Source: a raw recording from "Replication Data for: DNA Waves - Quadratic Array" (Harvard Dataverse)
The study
Cell-free polymer physics. Purified, fluorescently stained DNA solutions are driven by pressure through a square array of fixed micropillars and filmed. DNA length (1 to about 166 kbp), concentration, buffer and pressure vary between recordings.

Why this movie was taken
It is one of a pressure series (100, 200, 300, 500 and 1000 mbar) with 5 kbp DNA at 422 ng/µL in 5x TE with beta-mercaptoethanol (inferred 3%). Here the nominal pressure is 300 mbar; when it was switched on or off is unknown. Single-panel widefield fluorescence, 10x, mid-array (inferred). Grey is DNA-bound dye (YOYO-1 per the paper); brightness roughly follows local DNA amount and illumination. The dark lattice is pillars (about 18 µm pitch); walls are also dark. Scale about 1.60 µm/pixel (inferred). There are 225 consecutive raw frames, 101.7 ms apart, 100 ms exposure, covering 18.52 to 41.31 s of a 60 s recording. Contrast is fixed within this movie (gamma 0.8), so brightness is not comparable between movies. Single molecules are not resolved, flow direction is not recorded, and fluid can pass several pillars between frames. The recording was not selected for its content and may be uneventful.

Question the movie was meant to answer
How is the DNA fluorescence distributed across the pillar array at this pressure, and does that distribution change over time?

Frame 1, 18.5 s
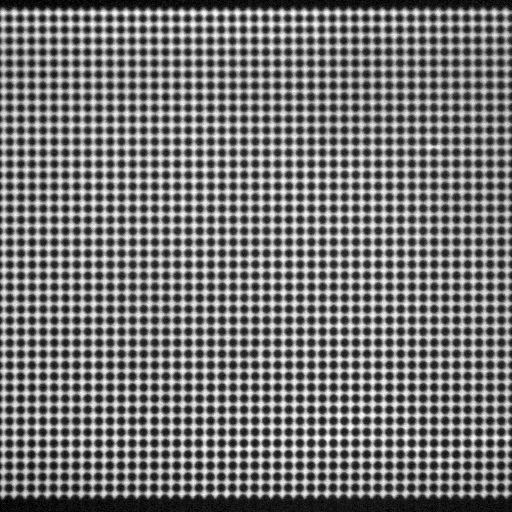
The system is a concentrated solution of dye-stained 5 kbp DNA filling the spaces between fixed pillars. Each molecule is about 1.7 µm long if stretched, but at rest coils to a few tenths of a micrometre, far smaller than the gaps. At 422 ng/µL the coils probably only just fill the solution: 5 kbp DNA at 327 ng/µL has been put at about 0.64 of the concentration where coils begin to overlap (PMC9611613), which scales to roughly 0.8 here, so neighbours interact but should entangle little. The pillars make flowing liquid repeatedly squeeze and expand. If this strains the chains faster than they relax, they stretch, store elastic stress and can push back on the flow. In related square arrays, 48.5 kbp DNA at several times overlap gathers into device-scale waves (PMC10893274). Short chains relax quickly, probably within tens of milliseconds, so this recording tests whether 300 mbar is enough to disturb them.

At present the DNA is spread almost evenly: every space between pillars is filled, right up to both side walls, with no sharp bands or clumps. The four-pillar junctions look brighter than the narrow gaps, most simply because they hold more open fluid and blur from the pillars darkens the gaps. Across the channel the signal is not quite level: it is high at one wall, about 8% lower in a broad lane some 90 µm in, highest near mid-channel and lowest at the other wall. Uneven light could cause part of this, and lanes richer and poorer in DNA could cause the rest. One frame cannot show whether the solution is flowing.

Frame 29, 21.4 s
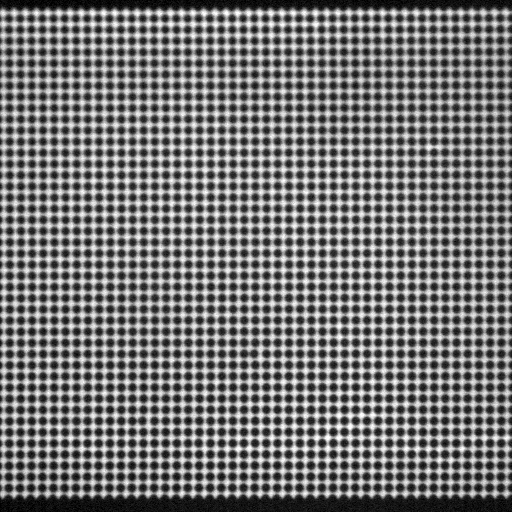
The DNA is starting to be redistributed very slightly across the channel, too faintly to see by eye. Between 18.5 and 21.4 s a broad lane about 190 µm from the dimmer wall loses about 0.4% of its signal relative to the whole field, and a lane within about 35 µm of that wall gains about as much. Both lanes run parallel to the side walls along the full length in view. A concentration wave would also vary along the channel, and none does: no wave front or clump crosses the array.

Diffusion alone is too slow to explain or erase this. A 5 kbp coil probably wanders only a few micrometres in this time, less than one pillar spacing. Lanes that are uniform along the channel are what flow would make by drawing out unevenness from upstream, so a slowly changing feed is a likely cause, though one short interval cannot rule out drifting light. If the solution is flowing, the lack of waves suggests that these short chains relax almost as fast as the pillars deform them. Fluctuations shorter than the 100 ms exposure would be averaged out.

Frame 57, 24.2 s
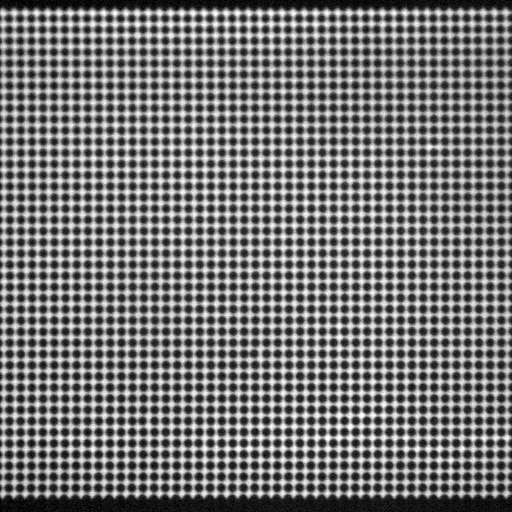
The faint cross-channel redistribution of DNA continues in the same direction from 21.4 to 24.2 s. The lane near the dimmer wall gains about 0.2% more, and the lane 190 µm from that wall loses about 0.2% more. Toward the brighter wall a second pair joins in: a lane about 50 µm from it falls and one about 110 µm from it rises, each by about 0.2%. Every space between pillars stays filled and no wave or sharp depleted lane appears, so this is a slow exchange between broad lanes and not an instability that grows and travels.

The dyed DNA fades by only about 0.15% over the 6 s so far, a loss shared by the whole field and distinct from the lane changes. Flow bringing in fresh molecules could keep the signal this steady, but so could a low light dose. A few slightly brighter junctions keep their positions, so they are not patches of DNA carried along by flow; small differences between pillars, uneven light or a little DNA stuck to the surface are likelier causes.

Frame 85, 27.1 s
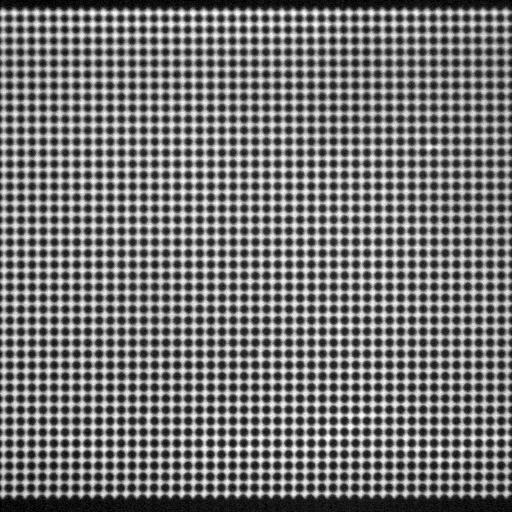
The DNA solution is flowing through the array. By 27.1 s, faint fluctuations in the lanes between pillar rows tend to reappear one frame later displaced along the channel, always favouring the same end, by roughly 15 to 150 µm. This is a weak statistical signal pooled over all frames so far and cannot be seen in single images. It implies speeds of up to about 1.5 mm/s, spread widely because fluid near pillars, floor and ceiling moves slowly.

One estimate helps interpret the absence of waves. Relaxation of 48.5 kbp DNA has been measured at 1.43 s (PMC10893274); scaled to 5 kbp by theory, that gives roughly 25 ms. At 1 mm/s a chain passes an 18 µm pillar spacing in about 18 ms, so it can relax largely, but perhaps not fully, between pillars. That is a Deborah number (relaxation time over passage time) near 1, whereas waves of the longer DNA in arrays of triangular pillars began only near 100 or above (PMC10603618). Meanwhile the lanes go on exchanging signal by 0.2 to 0.3%, and DNA is not visibly building up on the pillars or along the walls.

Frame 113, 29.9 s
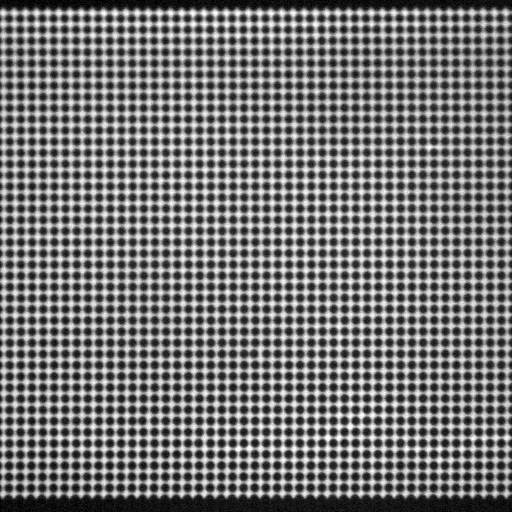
The flowing DNA keeps its slow exchange between lanes from 27.1 to 29.9 s: the lane near the dimmer wall gains about 0.4%, the lane 190 µm from that wall loses about 0.3%, and the pair toward the brighter wall changes by 0.2 to 0.3%. No wave forms, and along the direction of flow the DNA stays even.

One small bright spot between neighbouring pillars, about 215 µm from the brighter wall and near the upstream end of the view, keeps its place at about 14% above its neighbours. A free clump of DNA would be swept off within a frame or two, so this is stained material caught on a pillar or a surface, or a local defect. It sits in the same place, similarly bright, in the recordings of this series at other pressures, so it belongs to the device or is firmly stuck. It does not grow or trail a streak of bright or depleted DNA, so passing chains are not visibly collecting on it. That fits short chains that tangle and snag little.

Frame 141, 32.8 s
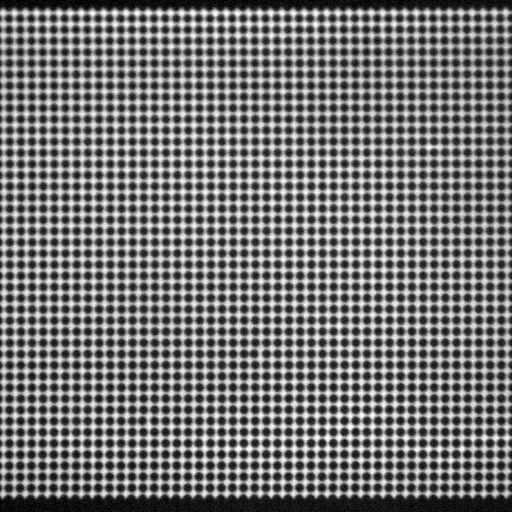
The lanes of DNA drift on in the same directions from 29.9 to 32.8 s, each by 0.1 to 0.4%, and no travelling wave appears. The lane 190 µm from the dimmer wall has now lost about 1.5% relative to the field since the start, and the lane beside that wall has gained about as much. The caught bright spot neither moves nor grows.

The dyed DNA across the whole field has faded by only about 0.8% in 14 s. Flow carries molecules through the 0.8 mm view in roughly a second, so each one is lit only briefly, and replacement probably accounts for much of the steadiness. Beta-mercaptoethanol, inferred to be present, probably adds to it: reducing agents of this kind are known to limit the light-induced cutting of YOYO-1-stained DNA by oxygen radicals (PMC12455114), and may slow fading as well. Cutting could matter mechanically, because shorter chains relax faster and store less elastic stress, but these frames cannot show whether any chains have been cut.

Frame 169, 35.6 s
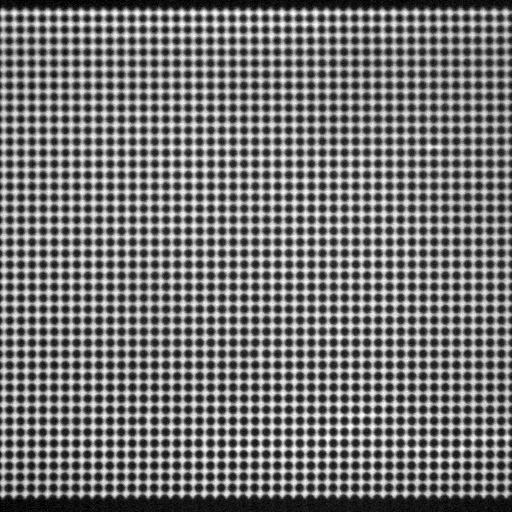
The exchange between lanes continues from 32.8 to 35.6 s: the lane 190 µm from the dimmer wall loses another 0.4%, the lane beside that wall gains 0.3%, and the pair toward the brighter wall shifts by 0.2 to 0.3%. The changes have run steadily one way for 17 s, without the rise and fall of a repeating wave. That favours a slow change in what reaches this part of the array, or streams shifting slightly sideways, over elastic stress acting here. The caught bright spot stays put.

The salt in the buffer probably contributes to the calm. DNA is strongly negatively charged, and in dilute buffers its segments repel each other, which swells and stiffens the coils. In 5x TE, dissolved ions should screen most of that repulsion beyond one or two nanometres, so 5 kbp chains stay fairly compact and overlap less than they would in weaker buffer. That would favour fast relaxation and little stored elastic stress, although this recording has no low-salt comparison to test it. Fluid motion can be inferred from the drift of faint fluctuations, but straining of single chains cannot.

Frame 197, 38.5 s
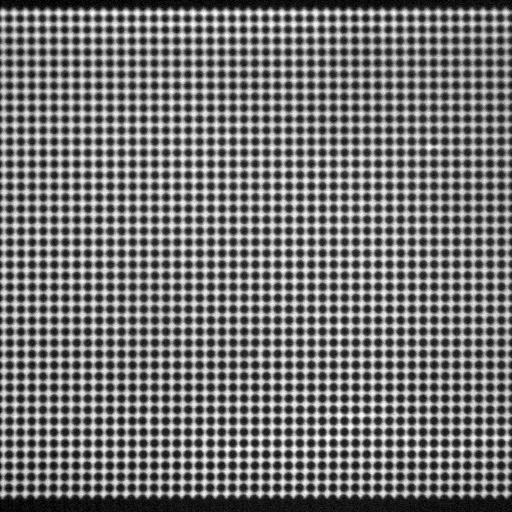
The DNA lanes still drift from 35.6 to 38.5 s, slower in one of them: the lane 190 µm from the dimmer wall loses only about 0.1%, while the lane beside that wall gains 0.3%. Since the start these two have moved about 2% in opposite directions. The caught bright spot holds its place and no wave forms.

Chain length probably matters more here than pressure. In polymer theory, relaxation time rises steeply with length, so 166 kbp DNA, about 33 times longer, should relax some 200 to 500 times more slowly than these 5 kbp chains, and more slowly still once the coils overlap strongly. By comparison, going from 300 to 1000 mbar would speed the flow only about threefold if flow scales with pressure. The 1000 mbar recording of this series also shows no sustained wave train, as that comparison would predict. In moving fluid, short chains can therefore stay nearly evenly spread along the flow where long ones would stay stretched between pillars.

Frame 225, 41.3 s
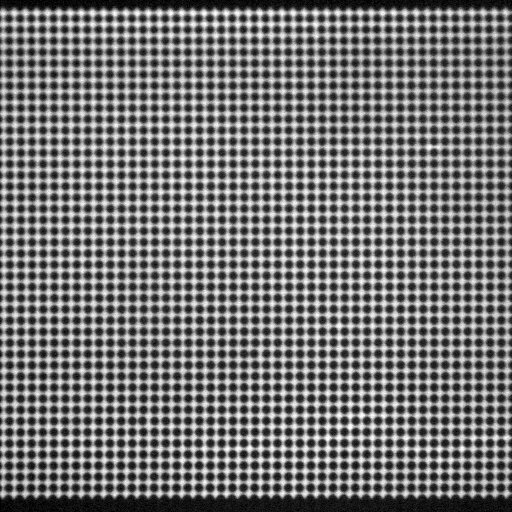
The flowing DNA ends with its lanes shifted but no instability. From 38.5 to 41.3 s the lanes change by another 0.2 to 0.3%, and the caught bright spot holds its place. For the question this movie was meant to answer, 5 kbp DNA at a nominal 300 mbar shows no travelling wave in almost 23 s: apart from the lanes, broad fluctuations stay below roughly 0.2%. Across the channel it does redistribute slightly, the lane 190 µm from the dimmer wall losing about 2.3% and the lane beside that wall gaining about 2.3% relative to the field.

The likeliest explanation for the lack of waves is still that these chains relax too fast, or store too little stress, to gather DNA along the flow. The lanes more probably record uneven solution drawn out from upstream, which this movie cannot confirm. Widefield light sums fluorescence through the channel depth, so chains shifting between floor and ceiling would leave the signal nearly unchanged, and any pattern shorter than the distance fluid moves in one exposure could be smeared out. Stretching of individual chains remains untested. Tracer beads, or a view of the inlet, would separate a changing feed from redistribution within the array.

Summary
The system is a concentrated solution of dyed 5 kbp DNA, probably near the point where coils begin to overlap, flowing between fixed pillars. The pillars repeatedly squeeze and stretch the liquid. Chains strained faster than they relax store elastic stress, which in longer DNA gathers molecules into waves (PMC10893274). Short chains probably relax in about 25 ms, helped by salt that screens the repulsion between their charged segments, so they should store little stress.

From 18.5 to 41.3 s the DNA filled every space between pillars, right up to both walls. Faint fluctuations shifted consistently toward one end of the channel, at speeds up to about 1.5 mm/s, so the solution was moving. No wave or clump formed or travelled, and no build-up or clogging appeared. Broad lanes parallel to the walls slowly exchanged up to about 2.3% of their signal, uniformly along the view, and the whole field faded by about 1.6%. One small bright spot between pillars stayed in place. The likeliest reading is that the chains relaxed too fast, or stored too little stress, to form waves, while the lanes carried slight unevenness from upstream. Stretching of individual chains was not visible.

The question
At a nominal 300 mbar the DNA is spread almost evenly, but not perfectly. Broad lanes differ by several percent across the channel, partly from uneven light. To the eye the frames at 18.5, 24.2, 29.9, 35.6 and 41.3 s look the same, but averaged along the channel they show a steady change: a lane 190 µm from the dimmer wall loses about 2.3% and the lane beside that wall gains about 2.3%. Along the flow the distribution stays even, with broad fluctuations below roughly 0.2%. The movie answers clearly for waves, but only partly for the effect of pressure, because switching on or off is not seen. Changes through the channel depth, and patterns short or brief enough to be smeared in a 100 ms exposure, would be missed.

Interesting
1. Broad lanes drift one way for nearly 23 s. They may be uneven solution drawn out from upstream, streams shifting sideways, or, less likely, slowly changing light. I am confident of the change, which matches in both halves of the view, and unsure of the cause. A second dye in the inlet, or a stopped-flow recording, would separate these.

2. One bright spot keeps its place without growing or trailing a streak, and is present in the other recordings of this pressure series. It may be DNA caught on a pillar that recruits few short chains, or a device defect. I am confident it stays, but unsure what it is. DNase treatment or a dye-free image would help identify it, and longer DNA would test recruitment.

3. The dyed DNA fades only about 1.6% in 23 s. Flow replaces molecules within roughly a second, and beta-mercaptoethanol may protect dye and DNA. I am sure of the steadiness and fairly sure that replacement contributes. Measure fading with and without it, in stopped and moving solution, and run recovered DNA on a gel to check for cutting.

